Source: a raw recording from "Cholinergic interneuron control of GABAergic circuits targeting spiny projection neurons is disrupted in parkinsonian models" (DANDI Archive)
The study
The authors ask how cholinergic interneurons, which release acetylcholine, influence the GABAergic interneurons that regulate spiny projection neurons, and whether this differs in mouse models of Parkinson's disease.

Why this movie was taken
It is one of many repeated trials collected to compare electrically evoked acetylcholine release between control and model mice; it was not chosen for what it shows. This is a control mouse (male C57BL/6; mouse 1, slice 3, field 1, trial 3), a 280 µm sagittal brain slice, with two-photon imaging of striatum at 920 nm. GRAB-ACh3.0 is a membrane sensor that brightens when it binds extracellular acetylcholine. Left: fluorescence, fixed contrast. Right: dF/F against the 3 s before the pulse, from -20% (black) to +150% (white). The field is a disc 50 µm across; corners and central dot are unscanned. 224 frames, about 51 ms apart, 0 to 11.46 s. A single electrical pulse from a bipolar electrode outside the field is logged at 4.95 s. Frames are smoothed in space and over 3 frames in time; fine flicker is photon noise. Motion and bleaching are uncorrected. No structures are labelled.

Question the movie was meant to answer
Does the acetylcholine sensor signal change around the electrical pulse, and if so when, where and for how long?

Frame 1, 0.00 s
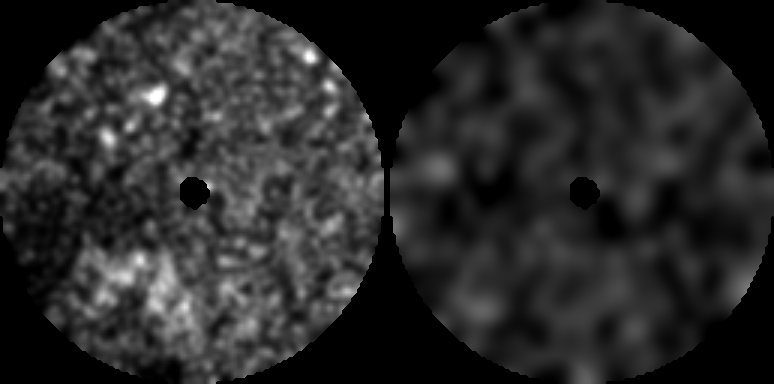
The striatal neuropil here is at rest, about five seconds before the pulse. Cholinergic interneurons make up only one or two percent of striatal neurons, but each spreads a very dense axon arbor. In other slice work they fire spontaneously, and acetylcholinesterase clears what they release quickly. Acetylcholine acts through nicotinic receptors, notably on GABAergic interneurons and dopamine axons, and through muscarinic receptors on spiny projection neurons and on the cholinergic terminals themselves, where it restrains further release.

GRAB-ACh3.0, built on a muscarinic receptor, sits in the membranes of expressing cells and reports transmitter reaching their surface, not the releasing axons. Its fine-grained fluorescence fits a mesh of thin dendrites and axons. The brighter patch and the dim area beside it probably reflect uneven expression, or a soma or fibre bundle excluding labelled membrane; brightness alone does not map acetylcholine.

The dF/F is near zero with small scattered patches above and below, as photon noise would give, so no release event stands out. Tonic acetylcholine could still be present, because it is folded into the baseline. The pulse should excite local axons together, testing how much acetylcholine they release and how fast it is cleared.

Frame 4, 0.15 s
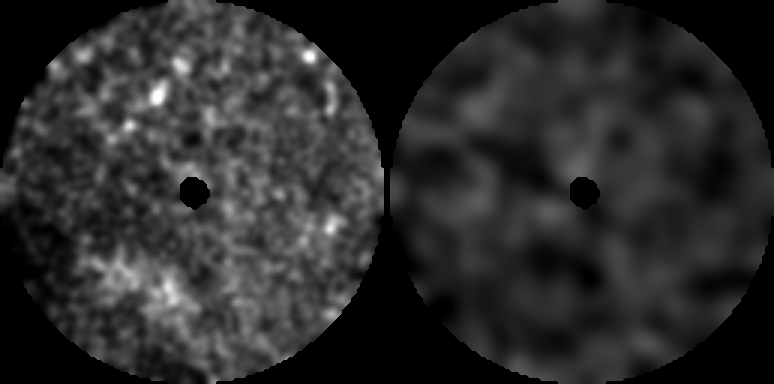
The striatal neuropil stays at rest, and no acetylcholine release stands out from the noise over these 150 ms. The faint dF/F patches come and go at scattered places. A weak one beside the unscanned centre lasts for three frames, but each frame shares data with its neighbours, so that persistence does not make it a release site.

The brightest sensor-bearing spots and the larger bright patch stay in place while dF/F there remains near zero. This supports the earlier reading that they reflect how much labelled membrane is present, not local acetylcholine.

Cholinergic interneurons in slices typically fire a few spikes per second, so 150 ms may contain few or none from any one cell. Single-axon release, quickly hydrolysed by acetylcholinesterase, could also be too small to see here. The quiet trace therefore argues against a large, synchronous release across the field, but it does not show that the axons are silent.

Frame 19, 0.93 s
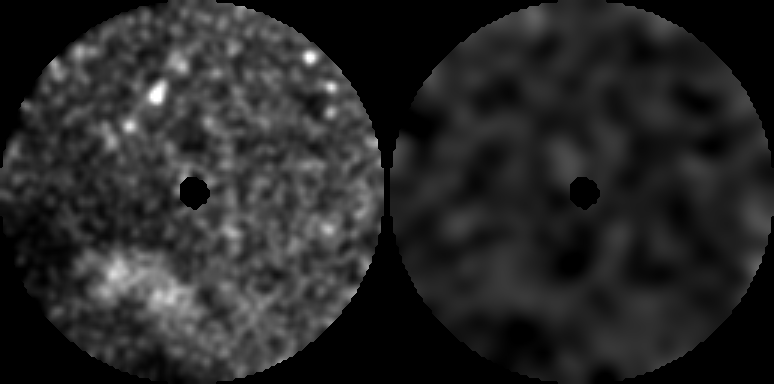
The striatal neuropil stays at rest: no acetylcholine release stands out over these 0.8 s. Faint dF/F patches appear in a different place each time and fade within a frame or two, with equally strong dips beside them, as noise would give.

The interval is now long enough that a cholinergic interneuron firing at typical slice rates would have spiked once or more. If axons here are active, they are probably firing out of step, each releasing too little, too briefly, to lift the sensor above the noise.

These frames precede the window used as the dF/F baseline (about 1.95 to 4.95 s), so they can show a slow change. The field average eases from about 7% to 1 to 3% above baseline. A smooth, shared decline of this size is probably sensor bleaching as imaging begins; falling acetylcholine tone could look the same, so tone cannot be read from it.

The brightest spots hold their positions, some lined up like beads, perhaps swellings along one sensor-expressing process, so the tissue is stable enough for a later rise to be trusted.

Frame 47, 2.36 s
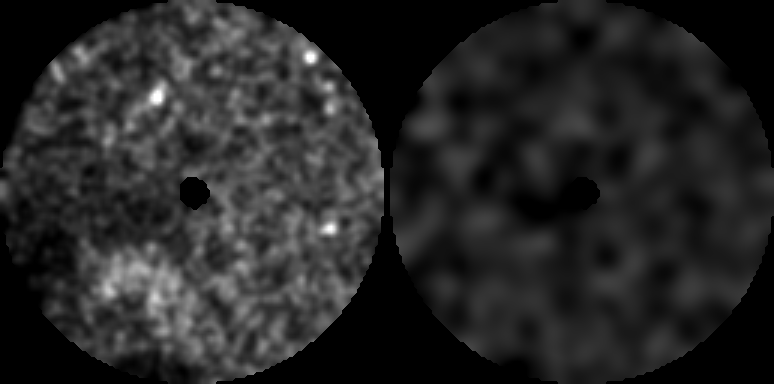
The striatal neuropil remains at rest through another 1.4 s, with no acetylcholine release that stands out from the noise. Weak dF/F patches recur toward the dim side of the field, but they change shape and place between samples and have dips of similar size beside them. Less sensor-bearing membrane there means fewer photons, so the same noise makes a larger fractional swing; a cluster of release sites is not needed to explain them.

Several bead-like spots brighten and fade slightly without a matching, lasting dF/F rise, so this is probably photon noise or a tiny focus shift rather than acetylcholine binding.

From about 1.95 s the frames belong to the dF/F baseline itself, so their average is zero by construction. A steady acetylcholine tone, set by ongoing firing against acetylcholinesterase, would be hidden; only a transient departure from it could show.

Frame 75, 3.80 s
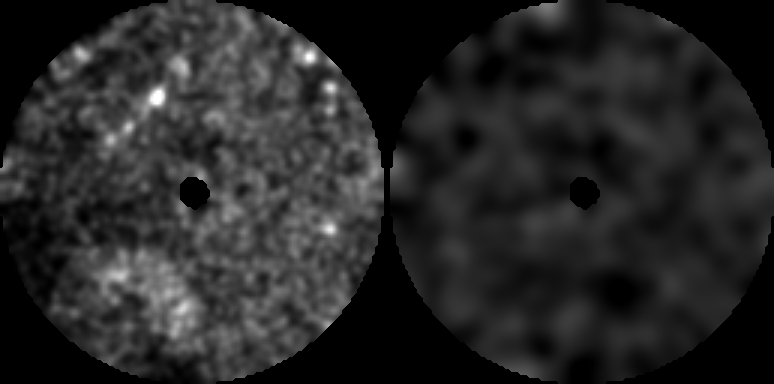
The striatal neuropil stays at rest for another 1.4 s, and no acetylcholine release rises above the noise. The dF/F patches, including one at the rim in the latest frame, change place from sample to sample, and none grows or spreads as a shared release event would.

Axon terminals here are therefore not being recruited together before the pulse. In the living animal, thalamic and cortical input can synchronise cholinergic interneurons; slicing cuts much of that drive, so any remaining firing is probably uncoordinated. Ongoing release could still matter: by acting on muscarinic autoreceptors it would set how much transmitter a single pulse can evoke, but this baseline-normalised signal cannot measure that.

The row of bright spots keeps its alignment across the samples, strengthening the idea of one beaded, sensor-expressing process. It could be a varicose axon or a dendrite, and it shows no lasting dF/F rise of its own.

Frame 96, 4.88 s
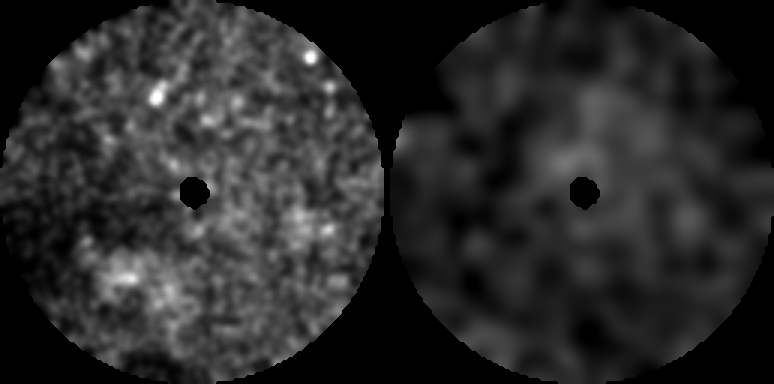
The striatal neuropil stays at rest until at least 4.73 s, then may be catching the first acetylcholine from the pulse. At 4.88 s, GRAB-ACh3.0 signal rises weakly over a patch beside and above the unscanned centre, broader and more coherent than the earlier fluctuations. This label precedes the logged pulse by about 70 ms, but smoothing over three frames can draw in light from a frame scanned during or just after it, so the rise need not be spontaneous.

If real, the rise probably reflects cholinergic axons depolarised together, with calcium entry releasing transmitter onto nearby sensor-bearing membrane. Its central location does not yet mark release sites, because different parts of the disc are scanned at different moments.

Caution is needed: dF/F falls at part of the rim and the lower beads of the aligned row fade, so noise or a small focus change could contribute. A larger rise that persists would confirm evoked release.

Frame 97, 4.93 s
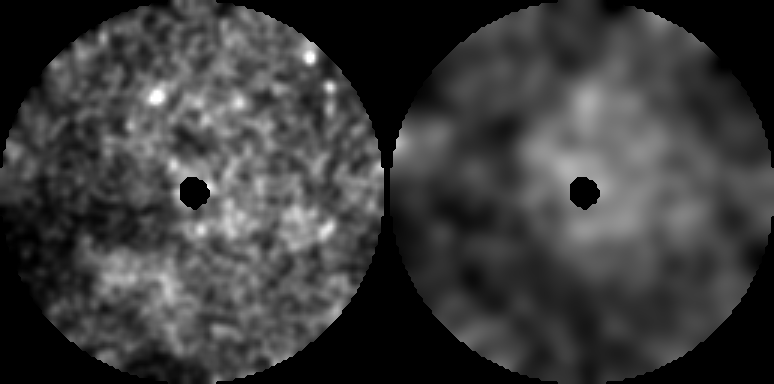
Acetylcholine is now reaching the sensor across much of the neuropil. The weak rise of the previous frame has strengthened and joined into one broad zone around and above the centre, roughly 50 to 90% above baseline at its brightest, far beyond the earlier fluctuations. This supports reading that rise as the start of evoked release rather than noise or spontaneous firing.

The pulse probably fired many cholinergic axons at once, so calcium entry released transmitter from varicosities throughout the mesh. The sensor's breadth of response fits many scattered sites better than one source.

The rim and the lower part of the field lag, but this need not be acetylcholine spreading outward. If the centre is scanned last in each frame, it alone would sample the moments just after the pulse, and frame averaging would pull that light into these labels. The brightest beads do not lead the rise, and the large bright patch barely responds yet, so expression and release remain separable.

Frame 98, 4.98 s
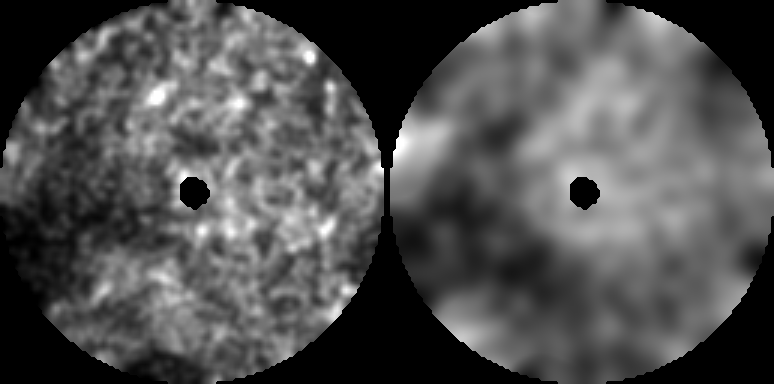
Acetylcholine release now registers across nearly the whole neuropil. Within about 50 ms the sensor's rise has extended from the centre to most of the upper and right-hand field and parts of the rim. The field averages about 50% above baseline, most of the upper and right-hand part lies between 35 and 90%, and the zone around the centre is near 85%. Such fast, broad recruitment fits many varicosities releasing together; the rim's catching up also fits the scan-order and averaging explanation, so it does not demonstrate a diffusing wave.

The response is uneven. The dim area and the neighbouring large bright patch rise only about 10 to 20%. Sparse release sites, a soma or fibre bundle excluding sensor membrane, or sensor-independent background could each explain this; the bright patch may be partly autofluorescent or already near sensor saturation.

The strongest rise, at the rim beside the dim area, had begun in the previous frame and now reaches the top of the scale. It could be a local release hotspot, but low baseline fluorescence or slight tissue movement could inflate it.

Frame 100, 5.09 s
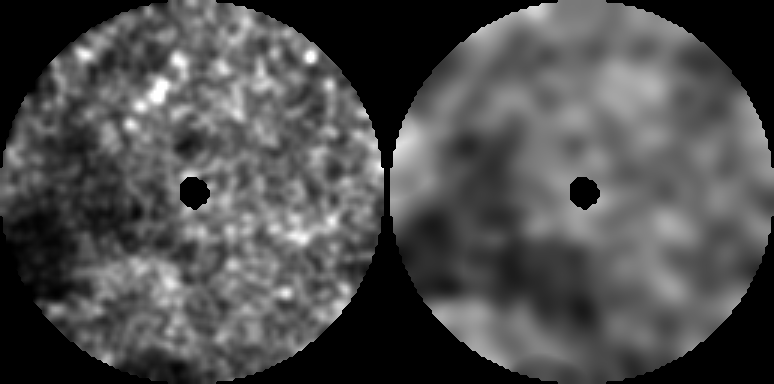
Acetylcholine binding to the sensor reaches its peak and begins to fall. The field average climbs to about 55% above baseline at 5.04 s, as the outer neuropil catches up, then drops to about 48% by 5.09 s. Near the centre, where the rise came first, dF/F has already slipped from roughly 85% toward 65%, while most of the upper and right-hand field holds above about 40%. The smooth central zone breaks into patches.

A single pulse probably caused one brief burst of release, with acetylcholinesterase already hydrolysing the free transmitter. GRAB-ACh3.0 probably responds and releases its ligand more slowly than this enzyme acts, so the sustained signal does not require continuing release.

The dim area and adjoining large bright patch do respond, but only by about 20%, with a sharper border toward the responding neuropil. This persistence favours a structural difference over noise. The rim spot beside the dim area dips only slightly from the top of the scale, too little to tell a lasting hotspot from an artefact. The aligned beads stand out again without a matching dF/F peak, perhaps because of focus.

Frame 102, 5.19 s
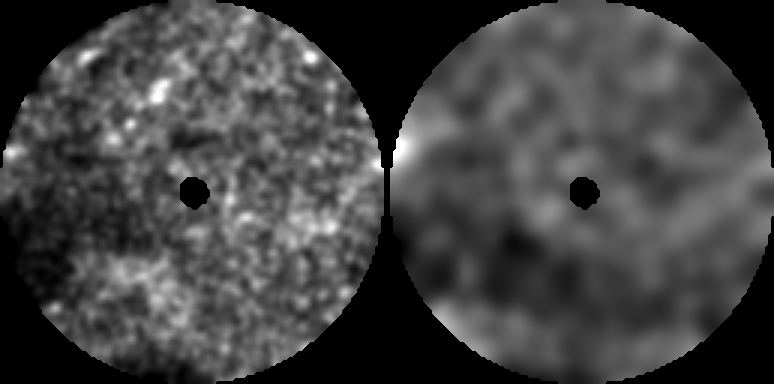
The acetylcholine signal is now falling across most of the neuropil. Over 100 ms, the upper and right-hand field slips from about 55% above baseline to roughly 35 to 40%, and the stronger patches beside the centre flatten. The decline is nearly simultaneous rather than a retreating front, which fits transmitter being removed locally throughout the mesh. Diffusion and acetylcholinesterase are probably clearing it within each small volume: in other striatal slices, inhibiting this enzyme lengthened single-pulse signals from the same sensor without significantly raising their peak (PMC13449880). Sensor unbinding would make the visible fall lag further. No second rise suggests renewed release from cholinergic axons, although ongoing weak release could be hidden.

The rim spot beside the dim area declines more slowly than its surroundings: its outer part shrinks, while a compact core stays at the top of the scale. A bright bead appears in that core, brightening while the neuropil fades, as the aligned beads change shape and some dim, so slight tissue or focus movement is likelier than a persistent release site. The dim area and neighbouring large patch stay only about 10 to 20% above baseline.

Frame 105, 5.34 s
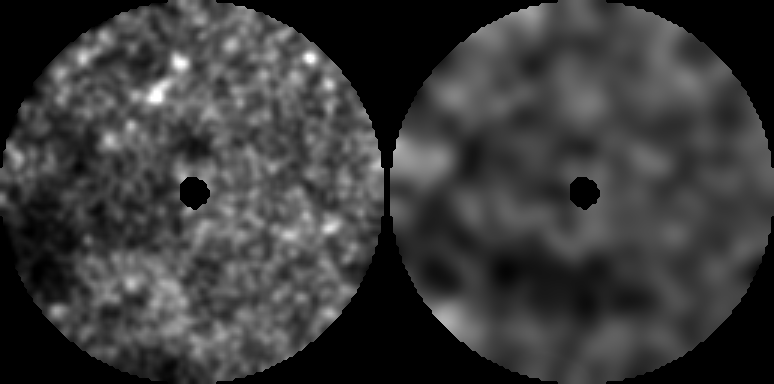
The neuropil is still clearing the evoked acetylcholine. Over these 150 ms, the sensor signal through the upper and right-hand field falls from about 35 to 50% above baseline to roughly 20 to 40%, with no second rise. The loss is gradual and shared, as expected if acetylcholinesterase removes transmitter around many release sites and the sensor then unbinds it. Vesicle release itself was probably over much earlier, so this slope should not be read as the lifetime of free acetylcholine.

The area below the centre, reaching from the large bright patch toward the right, is now close to baseline. It responded weakly, so it may simply have less to lose rather than faster clearance.

The strong rim spot drops from the top of the scale and shifts inward, while a second bead appears beside the brightest one. Both fit slight tissue or focus movement better than fresh local release, although local acetylcholine cannot be excluded.

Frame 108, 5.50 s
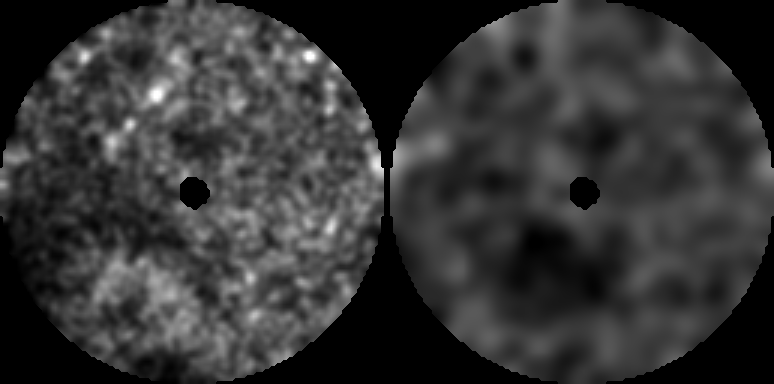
The neuropil has lost most of its evoked acetylcholine signal, but has not yet returned fully to rest. Through the upper and right-hand field, dF/F slips from about 20 to 40% above baseline to roughly 10 to 25%, about half a second after the pulse. With no second rise, this fits one burst of release followed by clearance by acetylcholinesterase, with GRAB-ACh3.0 unbinding more slowly and stretching the tail.

The region below the centre now sits slightly under baseline, by perhaps 5 to 10%. A post-pulse pause in cholinergic firing, or autoreceptor inhibition, could lower acetylcholine tone, but a patch this local, beside neuropil still above baseline, more likely reflects noise or tissue movement.

Movement gains support: sensor-bearing structures have shifted by about 0.1 to 0.3 µm since before the pulse, and the second bead fades while the lower beads of the aligned row reappear. The rim spot weakens along with them, so its slow decline was probably partly a focus effect rather than prolonged release.

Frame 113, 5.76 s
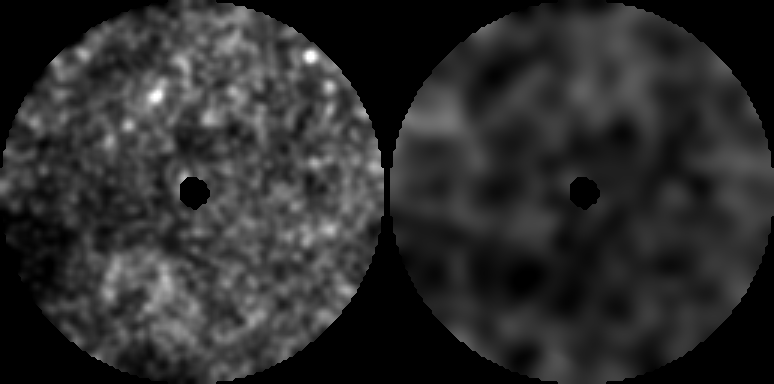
The neuropil is close to rest, about 0.8 s after the pulse, as the last sensor-bound acetylcholine signal fades. Through the upper and right-hand field, dF/F eases from about 10 to 25% above baseline to roughly 5 to 20%. Locally this is little larger than the patchy noise, but the whole field still averages about 8% above baseline, several times its pre-pulse variation, so a tail of bound or residual acetylcholine remains. The fall is much slower than the initial decline, as expected when little bound sensor is left to release its ligand.

The dip below the centre largely fills in within about 150 ms and breaks into small, shifting dark spots. A pause in cholinergic firing should lower tone more widely, so this brief, local dip was more likely noise or movement.

The rim spot beside the dim area fades, and a weaker patch then appears farther along the rim in the last frame only. With no shared rise, it is not evidence of renewed release.

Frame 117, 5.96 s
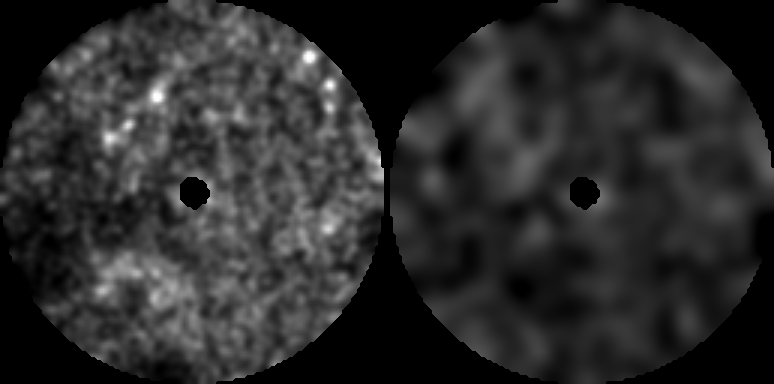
The neuropil is still finishing its recovery about one second after the pulse. In any one place the GRAB-ACh3.0 signal, perhaps 0 to 15% above baseline, breaks into patches and dips like those before the pulse. Averaged over the whole field, though, it remains about 7% up, roughly an eighth of the peak and well outside the pre-pulse variation. The tail is therefore real, probably sensor still releasing the last of its ligand after most free acetylcholine was hydrolysed, although slowly clearing acetylcholine could contribute.

No undershoot appears across the field, so any post-pulse pause in cholinergic firing did not lower acetylcholine tone enough to be seen here; the fading tail could hide a small dip.

The weak rim patch persists to about 5.86 s before fading. Frame averaging could stretch a brief fluctuation that far, so it still is not evidence of renewed release. The aligned beads sharpen while a faint streak nearby brightens without matching them, more consistent with noise or focus than local acetylcholine.

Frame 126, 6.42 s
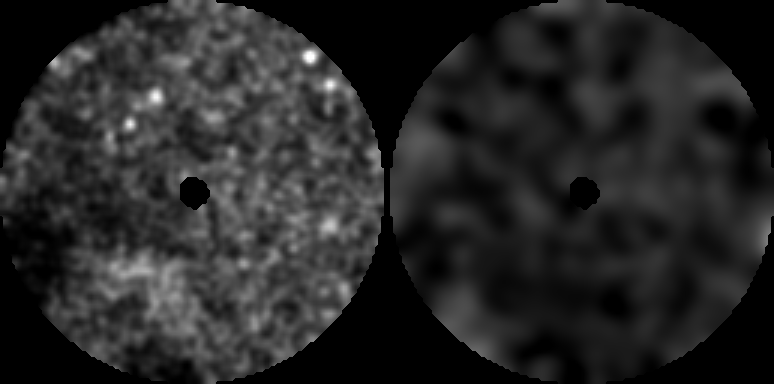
The neuropil completes its return to rest. Over these 0.46 s the field average falls from about 7% above baseline to about 1%, close to its pre-pulse range, so the last of the evoked acetylcholine signal leaves the sensor roughly 1.5 s after the pulse. The faint raised zone left near the aligned beads at 5.96 s breaks up within about 150 ms. Later patches and dips change place from sample to sample, including a weak patch at the rim near the dim area at 6.42 s.

No second wave of release follows. In other work, cholinergic interneurons can pause after strong synchronous activation and then fire a rebound; any such rebound here was too small or too poorly synchronised to lift the sensor. Muscarinic autoreceptors could still be restraining the terminals, but only a second pulse would reveal that.

In the aligned row, the lowest bead fades while the middle one sharpens, without a matching dF/F change, so focus or noise remains the likelier cause.

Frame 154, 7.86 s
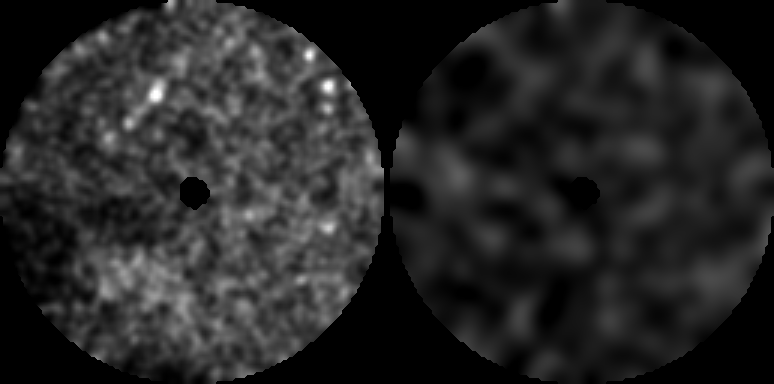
The neuropil stays at rest up to nearly three seconds after the pulse, with no further acetylcholine release that stands out from the noise. GRAB-ACh3.0 signal lies around its pre-pulse level, with neither a field-wide undershoot nor a slow late rise. Acetylcholine tone has therefore probably returned close to where it began, although opposing changes in tone and bleaching could cancel.

A weak dF/F patch recurs at the rim beside the dim area, around 6.42 to 6.68 s, 7.40 s and 7.86 s, but it changes shape and position and is comparable to fluctuations elsewhere. Spontaneous local release is possible, yet few photons from sparse sensor membrane, or slight movement, explain it more simply.

The top bead of the aligned row lengthens along the row, and by 7.86 s a faint bridge joins it to the next. This modestly supports one continuous, sensor-expressing process, without a matching acetylcholine rise.

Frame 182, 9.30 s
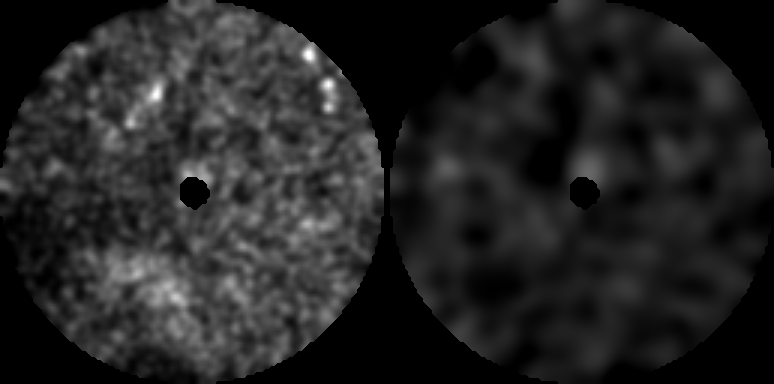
The neuropil stays at rest from about three to more than four seconds after the pulse, with no second acetylcholine release across the field. GRAB-ACh3.0 signal remains around its pre-pulse level, so the single pulse leaves no visible lasting change in acetylcholine tone, though a small change could be offset by bleaching.

At 9.30 s a compact patch beside the unscanned centre reaches perhaps 40% above baseline, near where the evoked rise first appeared. Unlike that rise, it is small, has a dark dip next to it and recruits no surrounding neuropil. Spontaneous release from a few varicosities is possible, but noise or slight movement is likelier unless it persists.

The weak rim patch near the dim area does not hold steady, further weakening the case for a local release site there. The bridge between the aligned beads breaks and re-forms, and the paired beads near the opposite rim dim at 8.33 s, the upper one by about a third, then recover. Slow movement is now clear: the sensor-bearing structures have drifted about 0.4 µm from their pre-pulse positions, and the brightest aligned bead is about a fifth dimmer, from focus change, bleaching or both.

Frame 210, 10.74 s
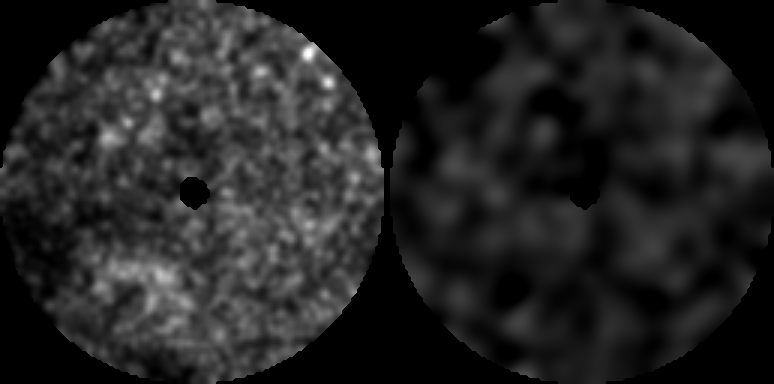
The neuropil remains at rest to almost six seconds after the pulse, with no second acetylcholine release across the field. GRAB-ACh3.0 signal stays scattered around its pre-pulse level, so release and breakdown are probably back near their original balance, though bleaching could mask a small shift in tone.

The compact patch beside the unscanned centre is gone by 9.56 s, so it was not lasting release. Two broader patches flank the centre at 9.76 s; the upper one is gone by 10.02 s, and weak signal below the centre keeps changing shape. Cholinergic varicosities firing spontaneously could do this, but dips of similar extent lie alongside, making noise or slight movement likelier.

By 10.74 s the top bead of the aligned row has dimmed while spots near its lower end stand out, without a strong, lasting dF/F change. Small focus shifts or noise remain the simpler explanation.

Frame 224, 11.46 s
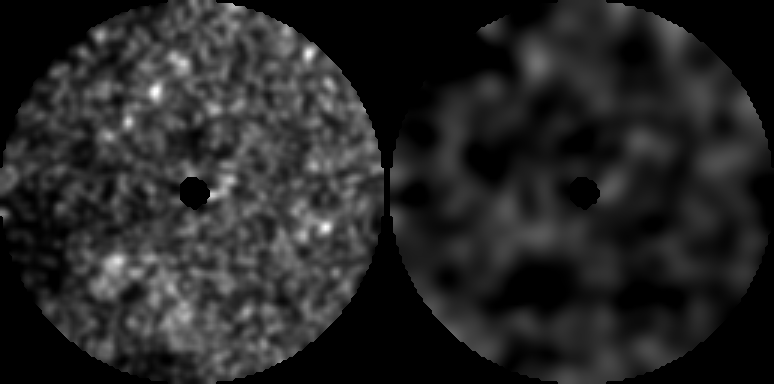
The neuropil ends the recording at rest, six and a half seconds after the pulse, with no second acetylcholine release. Weak patches and dips reshuffle between samples. At 11.46 s they grow stronger, beside the unscanned centre and near the rim, but deeper dips appear too; the last frame probably has fewer neighbours to average, so this is likely noise rather than varicosities firing.

The aligned beads join into a thin line around 11.00 to 11.20 s, further supporting one continuous process, with no acetylcholine rise following it.

In this trial, then, the pulse evoked one broad, uneven release. The field average peaked near 55% within about 100 ms, halved in about 0.3 s more, and left a small tail that merged with baseline by about 1.5 s. That fits synchronous release from many cholinergic varicosities, followed by rapid hydrolysis and slower sensor unbinding. Whether the axons were excited directly or through other inputs, and what the acetylcholine did to GABAergic interneurons, this recording cannot show.

